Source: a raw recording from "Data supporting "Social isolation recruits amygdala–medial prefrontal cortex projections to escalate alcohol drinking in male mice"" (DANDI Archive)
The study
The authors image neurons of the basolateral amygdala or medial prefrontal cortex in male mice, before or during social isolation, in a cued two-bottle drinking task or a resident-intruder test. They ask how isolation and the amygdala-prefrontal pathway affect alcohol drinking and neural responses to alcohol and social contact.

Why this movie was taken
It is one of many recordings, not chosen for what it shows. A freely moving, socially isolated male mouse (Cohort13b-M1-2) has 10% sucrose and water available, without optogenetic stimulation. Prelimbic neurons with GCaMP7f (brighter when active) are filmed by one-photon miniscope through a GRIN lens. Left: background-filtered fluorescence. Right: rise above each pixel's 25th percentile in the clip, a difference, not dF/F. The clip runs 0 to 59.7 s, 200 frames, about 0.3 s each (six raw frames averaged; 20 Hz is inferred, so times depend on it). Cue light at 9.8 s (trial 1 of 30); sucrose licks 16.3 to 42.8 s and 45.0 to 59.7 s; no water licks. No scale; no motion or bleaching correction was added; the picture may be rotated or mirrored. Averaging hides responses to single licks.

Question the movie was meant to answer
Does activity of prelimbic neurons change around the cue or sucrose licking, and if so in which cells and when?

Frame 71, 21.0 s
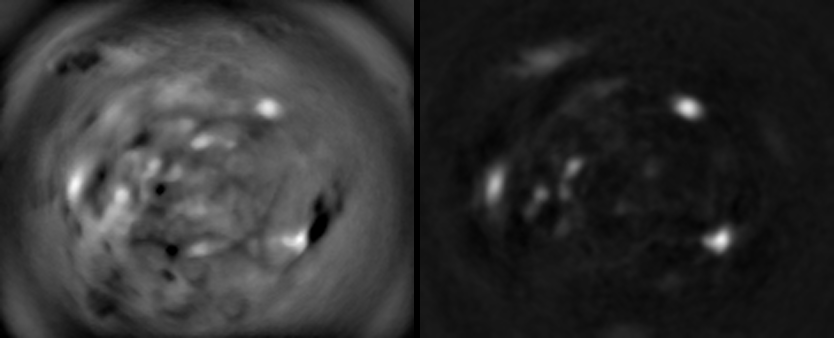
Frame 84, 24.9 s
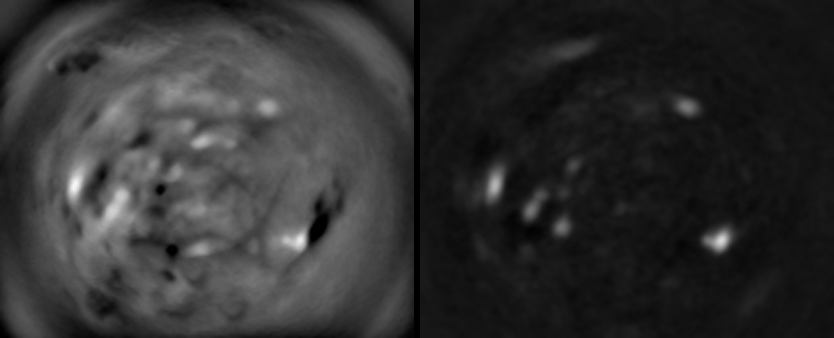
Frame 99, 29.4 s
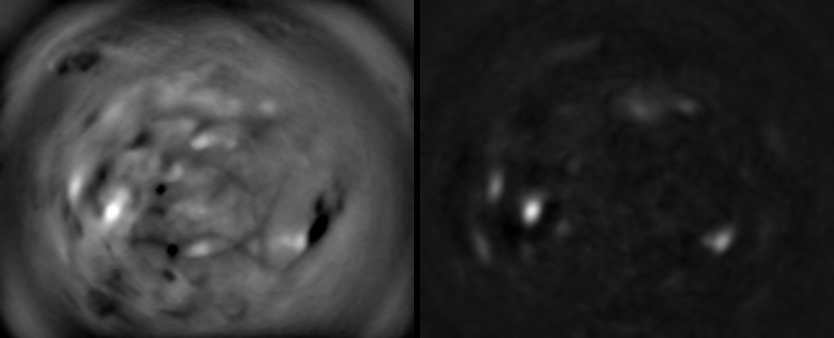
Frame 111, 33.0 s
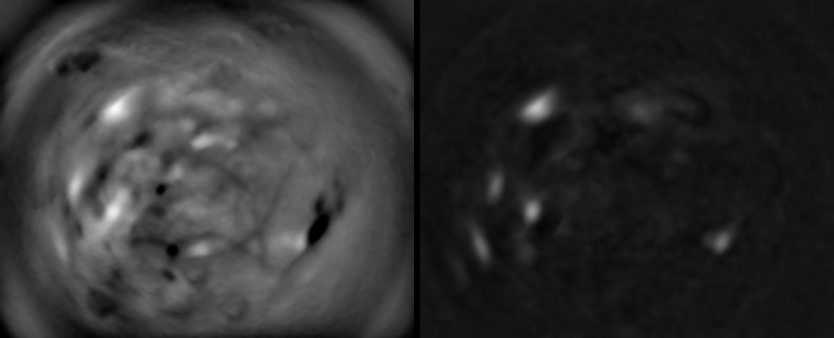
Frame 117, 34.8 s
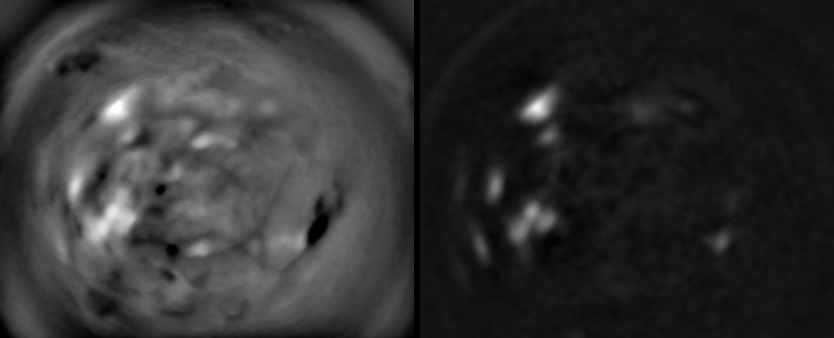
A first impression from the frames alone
One prelimbic cell fires in five episodes whose spacing keeps lengthening during drinking. Frames: the same spot brightens near 21-22, 27-28, 34-36, 45-46 and 58-60 s, so the gaps between onsets are roughly 6, 8, 10 and 13 s and each is longer than the last. The cell was quiet before drinking, and the series continues across the lick pause. The notes count the five rises but do not mention the progression. Inference: it could be a slowing intrinsic or network rhythm, adaptation building over consumption, falling motivation, or coding of elapsed time. Known from other work: medial prefrontal neurons can carry elapsed-time signals. Four increasing gaps could easily arise by chance in a cell chosen after looking.

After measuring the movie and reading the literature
One prefrontal cell bursts at steadily lengthening intervals
While an isolated mouse drank sugar water, one prefrontal nerve cell gave five similar bursts separated by about 6, 8, 10 and 13 seconds; the pattern is real in this one trial, but one trial cannot separate a slowing rhythm from chance or from unseen changes in drinking.

Two tests that would decide the meaning could not be run: following this cell through the other 29 trials, and comparing its bursts with individual licks. What follows concerns one cell in one trial.

In an isolated mouse drinking sucrose, that prelimbic cell stayed dark through the cue and the first four seconds of licking, then gave five calcium bursts at 20.4, 26.4, 34.5, 44.7 and 57.3 s. The gaps are 6.0, 8.1, 10.2 and 12.6 s, each 2.1-2.4 s longer than the last. The first reader's description is right.

The bursts come from one source. Four rises peak at the same spot; in the third a neighbour is brighter, but the cell rises too, and the 37 s event belongs to neighbours. Far-side pixels, both panels, five detection settings and coarser averaging all keep the increasing order. Focus and background do not track the cell, and burst size does not decline. Baseline subtraction and averaging cannot have made the series, but the clip ends during burst five, so what came next is unseen.

The meaning is uncertain. Four gaps increase by chance about 4% of the time, and the cell was chosen after looking. Only 2 of 21 sources have enough bursts to test. The other, the lick-onset source, also lengthens within drinking at 3 of 5 settings; counting both, 2 of 2 reaches P about 0.0015-0.002 at two settings but only about 0.04-0.05 at the rest. That favours slowing, but assumes independence and no selection. The smooth growth is rare (0.0003 to 0.006), yet was noticed afterwards and is tighter than frame timing should normally permit. Dropping burst 2 or 3 destroys the order.

A shared rhythm is not supported: other onsets do not cluster around these bursts, and the two series drift apart. Behaviour could contribute: burst four falls 0.3 s before logged lick resumption. Mean lick rate falls only about 7%, too little to double the gap, but micro-pauses are unknown.

Five other movies contain no such cell (0 of 29 at the middle setting), but chance predicts fewer than one there, so this absence says nothing.

The source paper averages cells around bout onset and, in passages read, does not discuss bursts within a bout. The nearest opened work reports prefrontal modulation at licking-bout edges; what remains new is only the order of burst times in one cell. My judgement: the observation is sound, and the slowing is most likely an accident of one trial, with a modest chance of a genuine adapting or time-keeping cell.

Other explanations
1. Bursts follow lick microstructure such as micro-pauses or swallowing (about 18%). For: burst 4 and a rise of the (75,185) cell occur near lick resumption, and that cell also starts with licking. Against: mean lick rate falls only from 6.8 to 6.3 per s, too little to double the gap; at uniform rates the gaps equal about 41, 55, 57 and 78 licks. Not testable without lick times.
2. Genuine slowing: adaptation, satiety or a slowing network rhythm (about 16%). For: smooth increase and a second, less robust lengthening series (3 of 5 settings). Against: no fall in burst size; other cells' onsets do not clearly slow (8, 8, 8, 5 per 11 s) or gather around this cell's bursts (7 against 6.5 expected, p=0.45); lag between the two series drifts from +4.2 to -0.9 s; one trial.
3. Code for time since first lick (about 5%). For: from first lick, intervals are 4.1, 6.0, 8.1, 10.2 and 12.6 s. Against: post hoc; time cells as modelled in PMC9651951 have one field each, and log spacing fails (last three log steps 0.59, 0.44, 0.37).
4. Overlapping cells, motion, focus or display artefact (about 1%). Against: rise position, far-side pixels, no relation to focus or background.

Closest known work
Nearest: PMC3622888 (passages opened): rat medial prefrontal neurons, lick-modulated ones mostly in rostral prelimbic cortex, change firing at start and end of licking bouts. Same area and behaviour; analysed around bout edges, with no lengthening series in the passages read. What is left as new is only the order of burst times inside one drinking episode, in one cell and one trial.
PMC13633117 (passages opened): source paper; same task, region and indicator; bout-averaged responses, no inter-burst intervals found.
PMC10781645 (passages opened): minute-scale periodic sequences in entorhinal cortex, and ultraslow periodic single cells in visual cortex and parasubiculum; similar seconds-to-minutes scale, other areas, wheel running, many cycles.
PMC9651951 (passages opened): logarithmically compressed hippocampal time cells; coarser coding of later time, but across cells and many trials.
PMC5426716 (passages opened): within-session decline of licking-burst number after sucrose devaluation; behaviour only, 3-min bins over 30 min.
PMC4375994 and PMC9519146 (not opened; abstract or its opening seen): prelimbic control of persistent licking; prefrontal time encoding.

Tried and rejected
Overlapping cells as the cause: rejected by difference images and far-side pixels. Missed or extra bursts: none at five settings, positive control 21/21. Motion, focus and background: no match. Projection: the recording is a single plane, not a projection; the right panel subtracts one constant per pixel, which cannot move onsets, and the left panel without that step gives the same series. Averaging: six raw frames per frame limits onsets to 0.3 s; coarser averaging keeps the order in 5 of 5 phases, but finer events cannot be excluded. Excerpting: the series runs into the clip end, so a later shorter gap would be invisible; the clip cannot create the order seen, but it does decide that exactly five bursts are counted. Whole-population slowing: not supported. Logarithmic time: log steps unequal; nearly even in square-root time after the first, post hoc. Falling mean lick rate as sole cause: too small. Absence in other movies as evidence: rejected, chance predicts it. The 20 Hz time base is inferred; a uniform rescaling would not alter order or ratios.

